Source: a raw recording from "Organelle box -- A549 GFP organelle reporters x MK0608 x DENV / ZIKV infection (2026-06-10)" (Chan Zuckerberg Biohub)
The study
Live A549 human lung adenocarcinoma cells, each well carrying one GFP organelle marker and one mCherry virus reporter, are filmed with or without dengue or Zika virus, and with MK-0608 (an inhibitor of viral genome replication) or its solvent DMSO.

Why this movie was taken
It is one field of many from the uninfected, DMSO (vehicle) control, well 02; fields of one well may overlap. Top left: GFP-tagged G3BP1, a stress granule marker, as a maximum projection that may not span the cells' whole depth. Top right: label-free phase, one plane. Bottom left: mCherry reporter pAL17, a Zika translocation sensor; from general knowledge, such sensors are anchored in the endoplasmic reticulum and enter the nucleus when cut by the viral protease. Bottom right: merge, GFP green, mCherry magenta. Spinning-disk confocal, 0.352 µm per pixel. Only 4 frames, at 0, 6, 12 and 18 h after the first, so cells can move, divide or detach unseen. Contrast is fixed across movies, gamma 0.7; the brightest parts can saturate. Bleaching, drift and focus are uncorrected.

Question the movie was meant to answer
Without virus or drug, how are G3BP1 and the reporter distributed in the cells, and do these or the cells change over 18 h?

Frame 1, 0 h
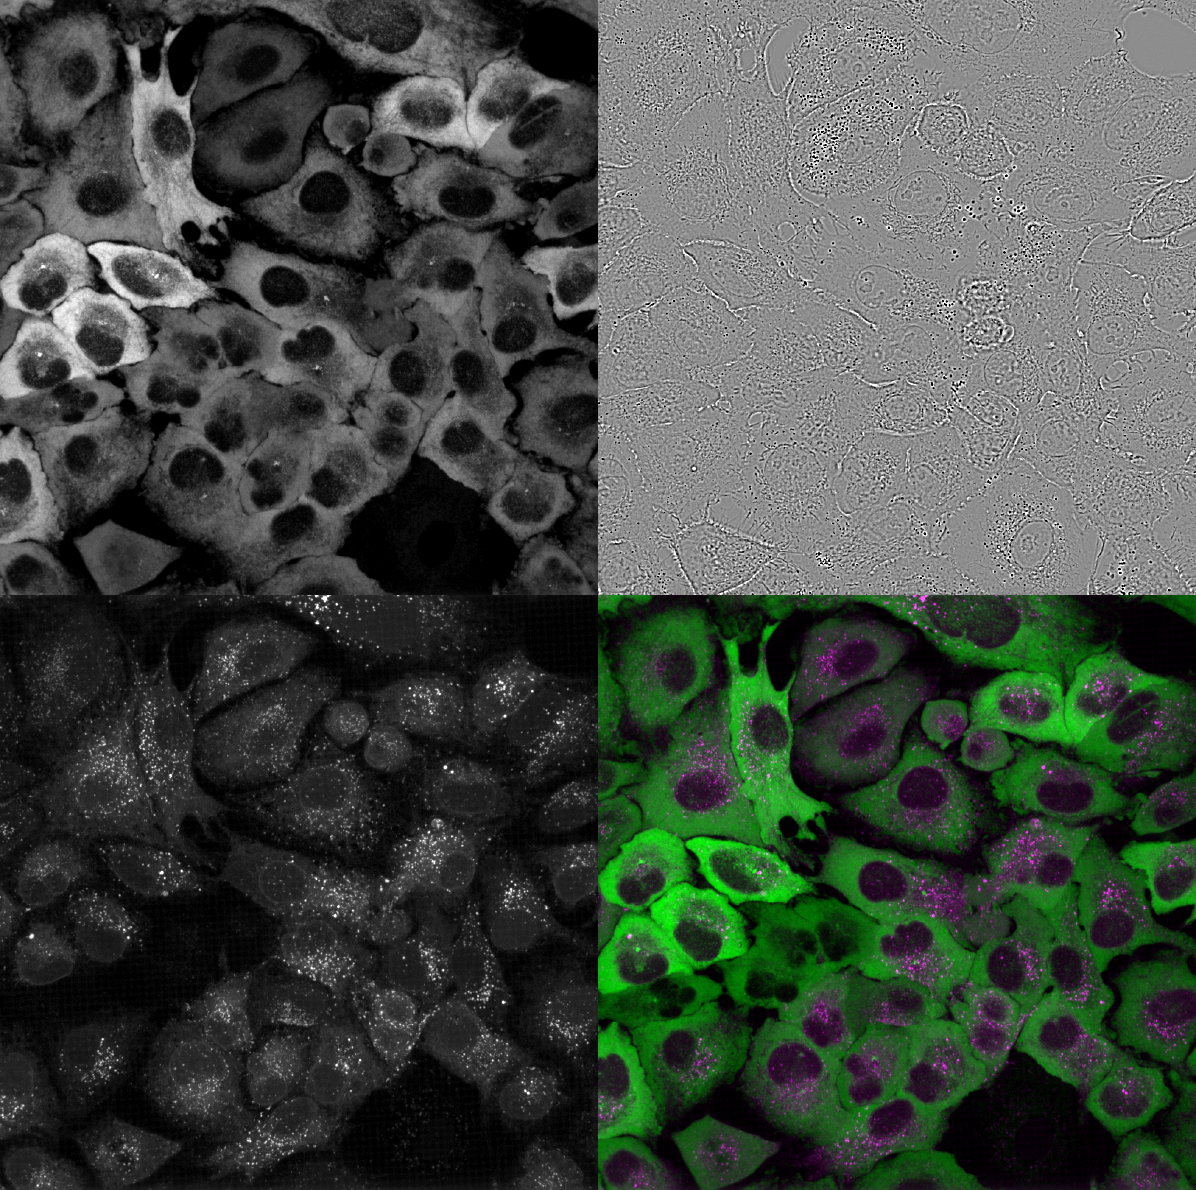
These A549 lung carcinoma cells form a nearly confluent sheet with a few gaps, and they carry two sensors of events that should not occur here. G3BP1 is an RNA-binding protein that is normally dispersed in the cytosol. When stress stalls translation, the released mRNA lets it condense with other proteins into stress granules. pAL17 should stay tethered to the endoplasmic reticulum until Zika protease cuts it, freeing mCherry to enter the nucleus. With no virus and only DMSO, this well shows how much either sensor changes by itself over 18 h.

The cells look largely unstressed at the start: G3BP1 fills the cytoplasm and is mostly excluded from nuclei. A number of cells hold one or two small juxtanuclear foci, which could be minor granules or aggregates, but none shows the many scattered granules of a full stress response. The reporter is uncut by its location, since nuclei show no clear enrichment. It forms a faint cytoplasmic haze, with a nuclear rim in some cells as expected for ER, plus many perinuclear puncta, possibly lysosomes retaining acid-resistant mCherry.

Expression varies: some G3BP1-positive cells lack reporter, one large cell has almost neither, and two neighbours are unusually dim in G3BP1. Several nuclei are lobed or multiple. Two small rounded cells with nuclei may be recently divided or poorly attached. A second pair of compact, rough-surfaced bodies, each about 15 µm across, lies on the sheet. G3BP1 fills them without a nuclear void and one carries a bleb, so they may be a cell finishing mitosis, or dying cells resting on their neighbours.

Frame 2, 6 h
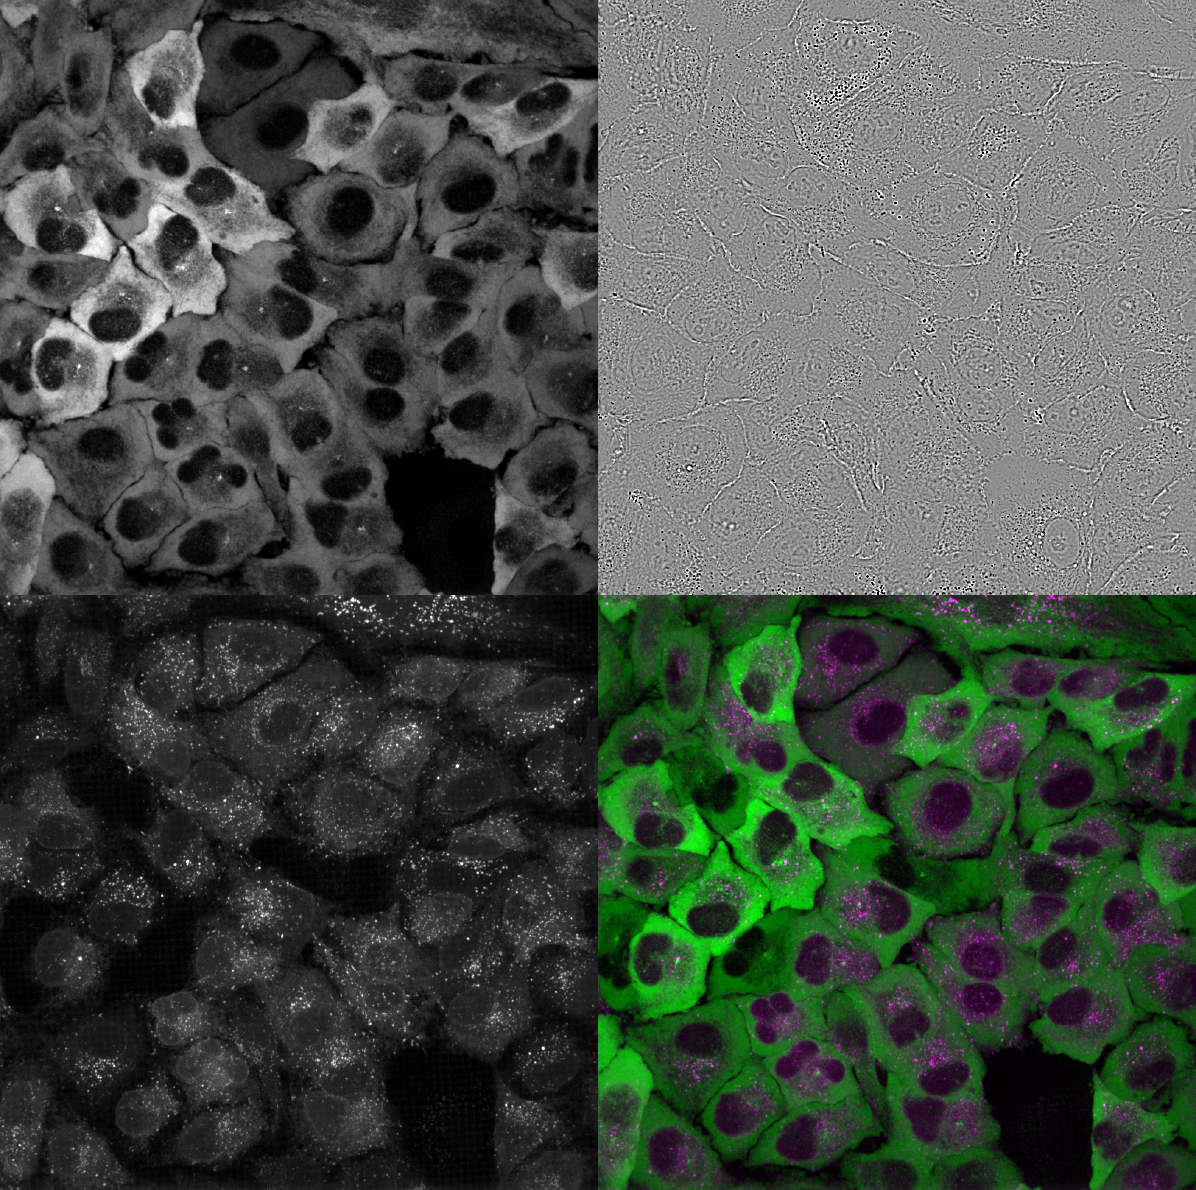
The cells have spread and rearranged into a tighter sheet without signs of stress. Most gaps have closed: the largest at 0 h measured about 700 to 840 µm², and none now exceeds about 170 µm². Neighbours press straight-edged borders against the large cell that lacks both markers. The group of strongly G3BP1-expressing cells has probably loosened, with dimmer cells lying among them. Neither rounded pair is still recognisable. Better-spread cells now occupy those areas, but with 6 h between frames, spreading, division, migration and detachment cannot be separated. No cell is caught in mitosis. The two G3BP1-dim neighbours are still two, packed with dark granules in phase, which makes them easy to recognise.

G3BP1 remains dispersed, and many cells have one or a few small foci beside the nucleus, often in its indentation. That position fits the centrosome and Golgi region, so protein collecting there seems likelier than stress granules, which usually scatter through the cytoplasm.

The reporter still shows no clear nuclear enrichment, and its puncta still cluster around nuclei, so there is no sign of cleavage. Reporter-poor cells persist, as do lobed nuclei, which are therefore not in themselves a sign of infection.

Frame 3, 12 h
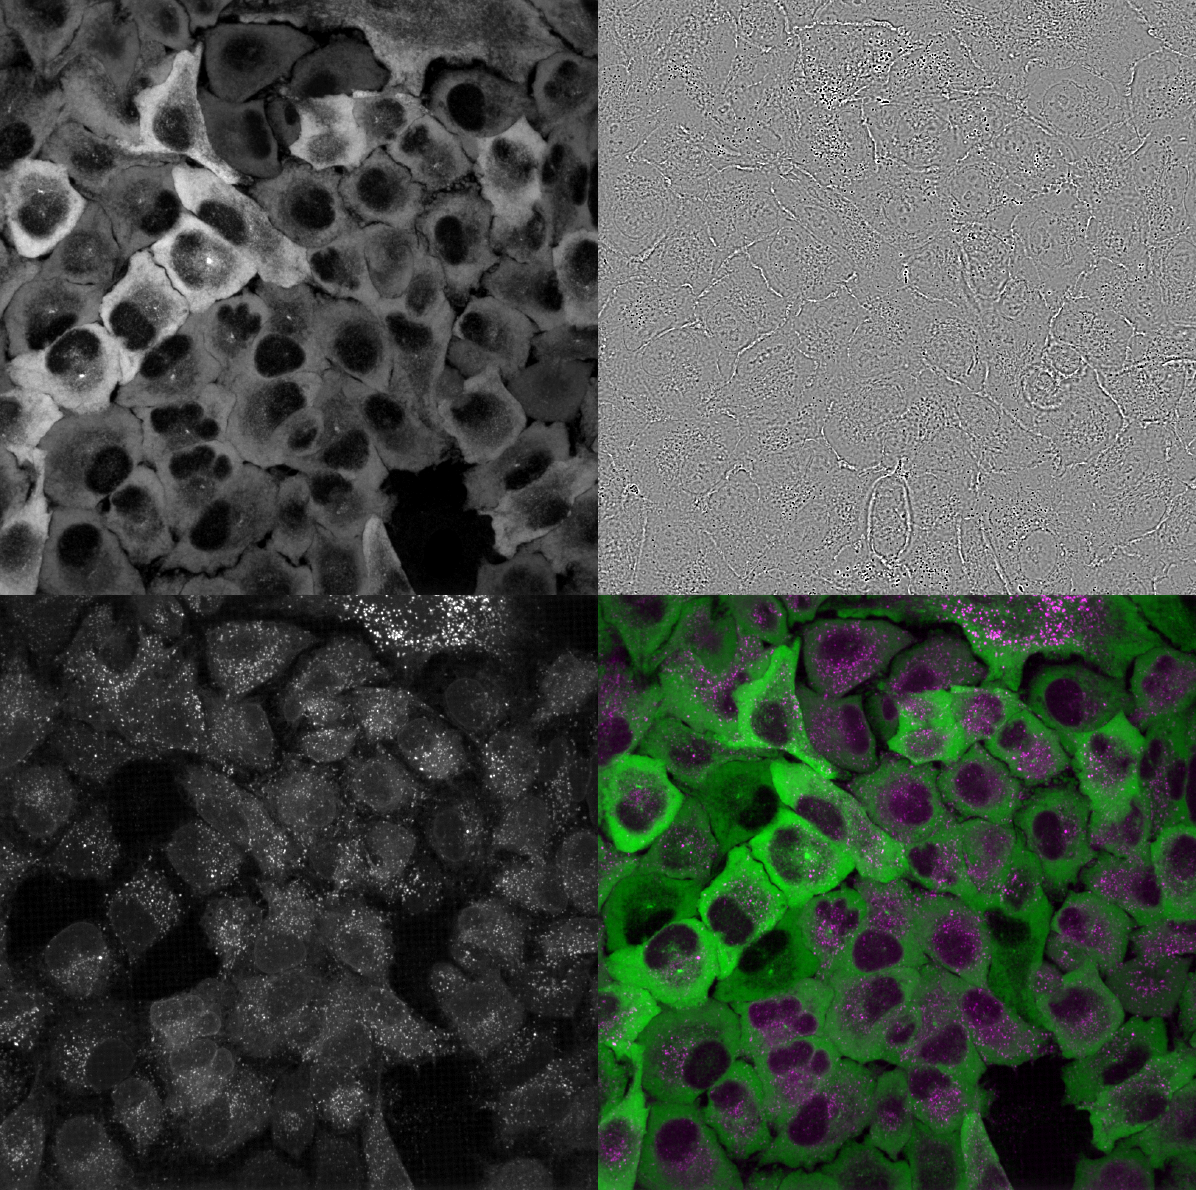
The sheet stays healthy and has begun to divide, as one recognisable family of cells shows. The two neighbours with dim G3BP1 and many dark granules were still two at 6 h. The upper one is unchanged, but the territory of the lower one now holds at least two similarly dim cells with separate nuclei, and a small third profile. Division explains this best, although no dim cell was seen dividing. Elsewhere two small rounded cells with sharp phase outlines, each about 15 µm across, lie side by side without a clear G3BP1 nuclear void. They may be daughters just separated, or rounded cells sitting on the sheet. More small cells also fit between their neighbours. Neighbours push ragged protrusions and a G3BP1-bright wedge along the unlabelled cell's border, which was straight at 6 h, so that contact is being actively remodelled.

G3BP1 remains cytosolic, with one or a few juxtanuclear foci in many cells. Similar foci at each time point and no scattered granules suggest a standing protein accumulation rather than a developing stress response. Two neighbouring cells keep strongly lobed nuclei, suggesting a stable abnormality rather than imminent death.

The reporter still gives no sign of cleavage. Faint signal over some nuclei was already present at 6 h, possibly ER above or below them or low leakage. One large flat cell at the field's edge shows brighter, denser puncta, perhaps from greater mCherry accumulation. Its large nucleus, in view at 0 h, is now mostly outside, so a different part of the cell is being compared.

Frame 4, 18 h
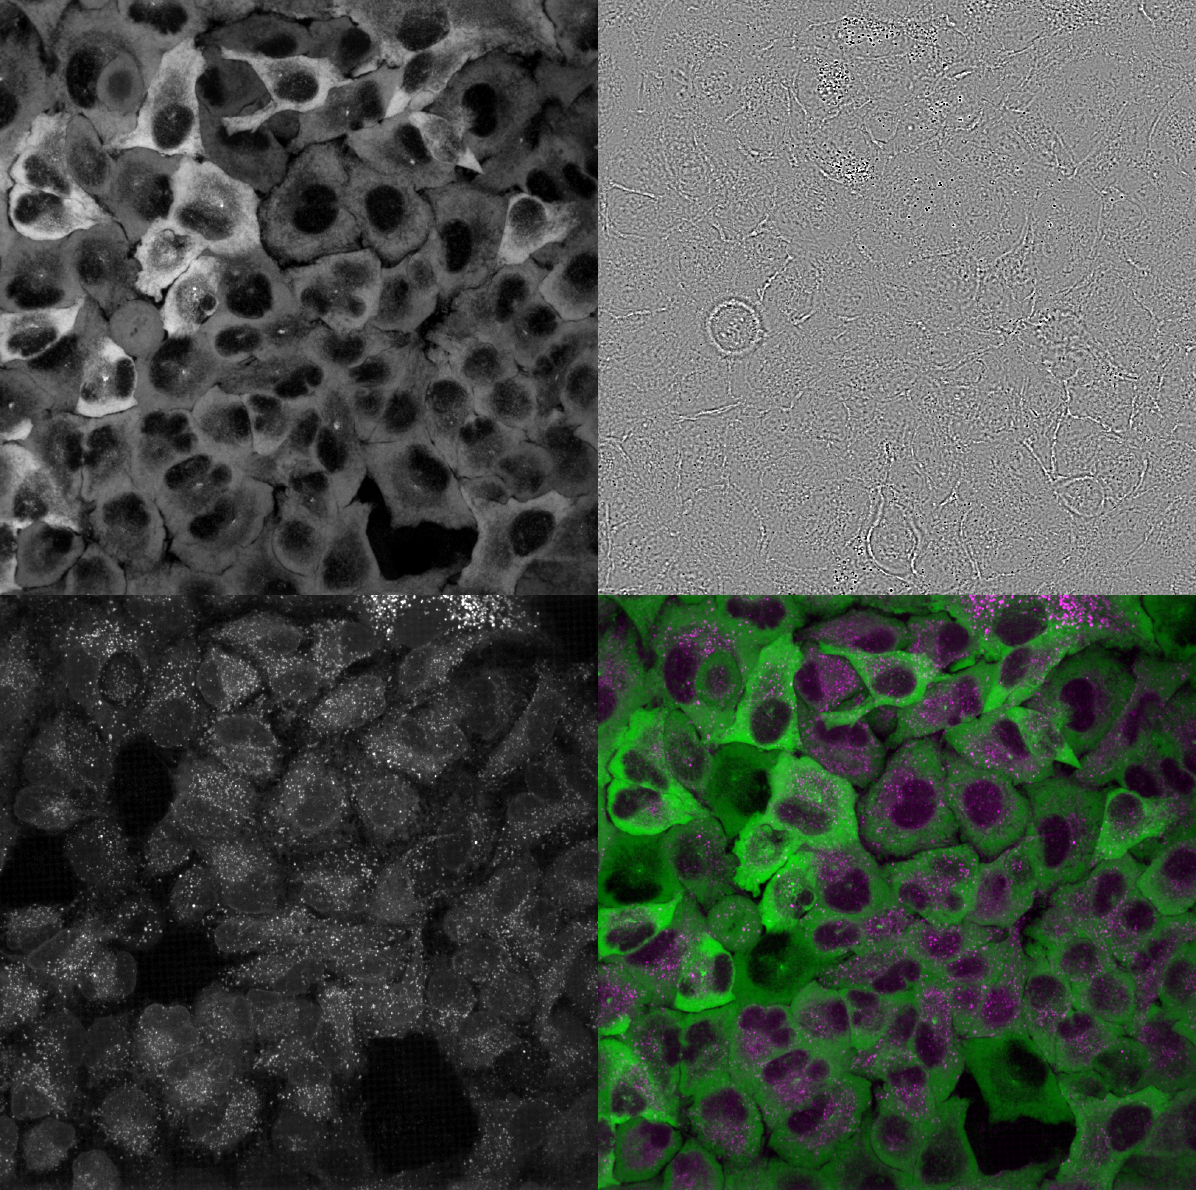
The sheet is still proliferating, and this frame holds the clearest mitotic candidate. One cell beside the strongly G3BP1-expressing group has rounded up to about 19 µm, with a phase-bright rim. G3BP1 fills it without the usual nuclear void, as expected once the nuclear envelope has broken down, and faint dark patches at its centre may be condensed chromosomes. The G3BP1-dim family has grown again: the upper member, single at 12 h, is replaced by smaller dim cells, so at least four now lie where two lay at 6 h, with brighter neighbours wedged between them. More, smaller cells also crowd the middle of the sheet. A G3BP1-positive, reporter-negative cell covers part of the area held by the unlabelled cell, whose exposed area has halved since 12 h, from about 1,300 to 660 µm².

G3BP1 elsewhere remains cytosolic with juxtanuclear foci. Two small bright cells look less typical, one ragged-edged and one with several foci. Local stress, damage or recent division is possible, but the pattern is not shared by the sheet.

The reporter remains in perinuclear puncta and haze without clear nuclear enrichment. Its diffuse haze is about a quarter brighter than at 0 h, a slow rise through every frame. Accumulating reporter or thicker, more crowded cells could explain that, and bleaching could not. Over these four time points, vehicle-treated cells move and divide without widespread granule formation or sensor cleavage.

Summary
These A549 cells report on two processes. G3BP1 normally stays dispersed in the cytosol and condenses into granules when stress stalls translation. The pAL17 reporter should stay anchored in the ER until Zika protease releases mCherry to the nucleus; a comparable dengue sensor works this way (PMC9640912). Without virus, neither response developed visibly across the sheet.

At 0 h the sheet was nearly confluent with a few gaps, G3BP1 was cytosolic, and the reporter formed haze and perinuclear puncta. By 6 h most gaps had closed, and the group of strongly G3BP1-expressing cells had probably loosened. By 12 h one of two G3BP1-dim, granule-rich cells had apparently divided, and neighbours were reshaping their border with the unlabelled cell. At 18 h the dim family numbered at least four, another cell had rounded as if in mitosis, and a G3BP1-positive cell occupied part of the unlabelled cell's former area. Migration and division therefore changed the sheet, while both sensors kept much the same distribution. The 6 h gaps hide how individual cells moved, divided or were lost.

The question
G3BP1 is cytosolic and mostly excluded from nuclei in all four frames, with one or a few juxtanuclear foci in many cells. The reporter remains in haze and perinuclear puncta: its diffuse signal over nuclei stays near that of the nearby cytoplasm (median ratio 1.0 to 1.2, 14 to 27 nuclei per frame). Its haze brightens by about a quarter over 18 h, as in two other fields of this well. The cells become more crowded and rearrange; the 0 and 18 h frames show this best. Two small G3BP1-bright cells at 18 h may be stressed, damaged or newly divided.

The movie answers the distribution question clearly for this field, but the question of change only partly. Granules lasting minutes to hours could fall between frames. The haze rise is not bleaching, but accumulation, cell thickness and focus cannot be separated. The sensors can respond: in one Zika-infected, DMSO-treated field of the same experiment, bright granules scatter through many cells by 12 h and the nuclear ratio rises from 1.0 to about 3 by 18 h. Without an untreated well, a DMSO effect cannot be excluded.

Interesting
1. G3BP1 foci sit beside nuclei at every time point, often in an indentation. They may be protein collected near the centrosome, or small granules. I am fairly sure of the position and unsure of the identity. Staining for pericentrin and a second granule protein such as TIA1, with arsenite and cycloheximide treatment, would separate these.

2. Two neighbouring cells with strongly lobed nuclei can probably be followed from 6 to 18 h. Earlier faulty mitosis could explain this, as could a lamina defect. Persistence is likely, the cause unknown. Filming a DNA marker every few minutes and staining lamins would test it.

3. At 18 h a round profile about 16 µm across lies against an elongated nucleus in the upper part of the sheet. It has a G3BP1-containing rim, a dimmer nucleus-like centre, its own reporter puncta and a reporter-poor margin. It could be one cell inside another (entosis, in which the outer nucleus becomes crescent-shaped, PMC7563411), or merely a rounded cell lying above or below its neighbour. Confidence is low. A membrane dye with full-depth stacks would decide.

